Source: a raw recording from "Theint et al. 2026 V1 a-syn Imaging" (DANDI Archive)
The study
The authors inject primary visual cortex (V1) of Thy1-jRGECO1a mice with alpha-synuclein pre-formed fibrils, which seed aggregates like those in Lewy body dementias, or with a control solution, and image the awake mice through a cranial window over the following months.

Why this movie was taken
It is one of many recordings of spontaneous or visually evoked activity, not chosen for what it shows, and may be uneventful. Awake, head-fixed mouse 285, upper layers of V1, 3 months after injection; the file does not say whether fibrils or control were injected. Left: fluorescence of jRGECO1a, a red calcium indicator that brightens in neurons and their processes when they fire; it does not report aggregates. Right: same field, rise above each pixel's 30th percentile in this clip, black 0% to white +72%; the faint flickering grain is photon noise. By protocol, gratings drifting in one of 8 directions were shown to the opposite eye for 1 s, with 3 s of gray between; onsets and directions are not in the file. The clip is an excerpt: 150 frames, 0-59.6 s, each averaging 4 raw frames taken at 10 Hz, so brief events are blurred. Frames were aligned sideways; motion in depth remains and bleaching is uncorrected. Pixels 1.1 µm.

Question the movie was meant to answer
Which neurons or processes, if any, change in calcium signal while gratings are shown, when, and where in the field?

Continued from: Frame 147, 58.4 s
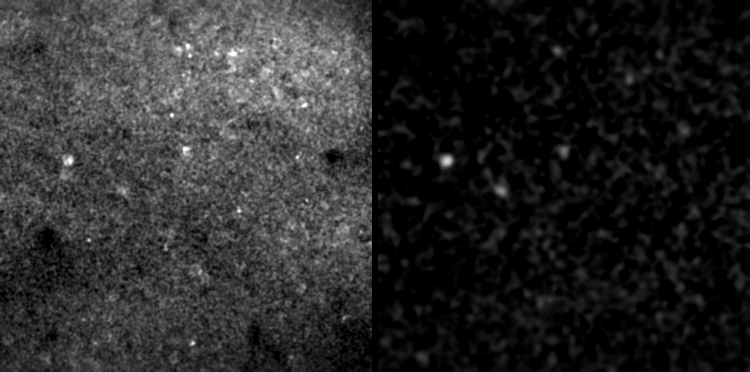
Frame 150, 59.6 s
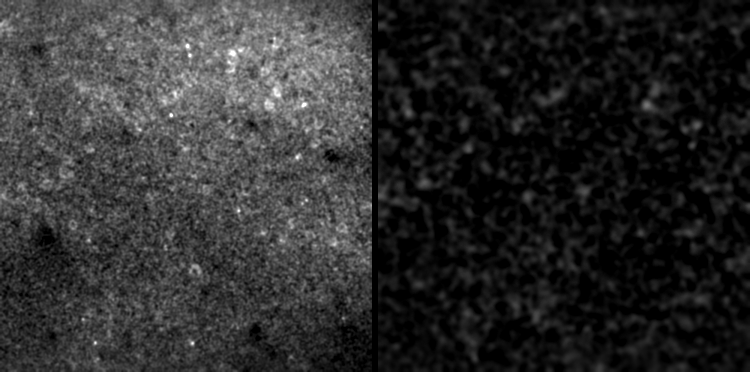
The last scattered bout ends and the network finishes with diffuse neuropil signal and only weak somata. The bright left-side soma of 58.4 s drops to a dim ring by 58.8 s, losing about three quarters of its signal in 0.4 s, which fits calcium clearance with a half-time near 0.2 s. The dim ring around a dark nucleus is how this cell looks at rest, so its bright, filled profile was firing and not a different plane.

A left-edge soma flares at 58.8 s and leaves a trace at 59.2 s, which could be a brief spike burst. The neuropil then rises slightly, most clearly on the left at 59.2 s, when a grating response would be due; by 59.6 s several left-side rings and one weakly raised upper-right soma are visible, a weak echo of the pattern 32 s earlier.

Over the minute, neurons fired in brief, scattered bouts. Two regularities betray the stimulus: the neuropil tends to peak every 4 s, and the cells active at that phase repeat after 32 s, the length of an eight-direction sequence. Much of the other firing, including the strong lower-right burst at 50.4-51.2 s, shows no such repeat.

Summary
Upper-layer V1 neurons here keep calcium low at rest and admit it when they spike; jRGECO1a then brightens and, with a half-decay of 110-180 ms in this kind of mouse (PMC6181368), fades within a frame or two. Most somata are too dim to see until active, against a glow of neuropil.

From baseline at 0 s, small, changing sets of somata fired in bouts of about a second or less throughout the minute. The neuropil rose and fell by up to about 12%. Its larger peaks (2.8, 7.2, 15.2, 19.2, 31.2, 35.2, 39.2 and 47.6 s) fall at nearly the same phase of a 4 s cycle; others (38.0, 49.6, 52.4 s) do not. The cells active at that phase tend to be the same ones 32 s later. By 59.6 s only weak somata remained.

Puncta, vessels and fine tissue structure stayed steady, so depth motion, though not excluded, does not explain the main changes.

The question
Largely answered, although the file holds no onsets. The field brightens with a 4.0 s period, as in other grating recordings of this dataset but not in one made before a black screen, so part of the neuropil signal is probably grating-driven. The active pattern also repeats after 32.0 s, eight cycles, which suggests eight directions in a fixed order. The repeat is confined to about 1 s of each cycle (for example 3.2-4.0, 7.2-8.0, 11.2-12.0 s), probably the response to the 1 s grating.

Probable responders: a lower-right soma (6.8-8.0 and 38.8-40.0 s only); a soma beside the left vessel with a lower-right cell (11.2, 43.2 s; also 27.2 s); a left-side pair (7.2, 39.6 s); the left-edge cell (3.2, 15.2, 31.2, 35.2, 47.2 s) with a central soma (3.2, 15.6, 35.2, 47.6 s); and a soma to the side of the lower ring (23.2-24.0, 55.2-56.4 s). They are scattered, not clustered. Others fired outside this window, such as a left-side soma with twelve bouts and the lower-right soma at 50.4-51.2 s. Which direction drove which cell is not answered, and nothing here bears on fibril treatment.

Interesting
1. The left-side soma often fires every 4 s or so (0.8, 4.8, 9.2, 13.2, 17.6 s; 38.0, 42.0, 45.2 s), mostly 1.5-2.5 s before the next grating response is due. It may be driven by the gray screen, a rebound or anticipation of the next grating. Moderate confidence in the timing, low in the cause. Test: vary the gray interval and omit gratings.

2. The soma beside the left vessel and its lower-right partner respond at 11.2, 27.2 and 43.2 s, 16 s apart. If directions advance in equal steps, these are opposite directions of one orientation, so the cells may be orientation-tuned. Low to moderate confidence. Test: read the stimulus log and average more repeats.

3. The neuropil follows the 4 s cycle more reliably than most single somata do, as reported for V1 neuropil (PMC5519560), yet it also rises off-phase, as at 49.6 s. Shared visual input and arousal may both feed it. Moderate confidence. Test: record pupil and running, correct depth, and image axons and dendrites separately.

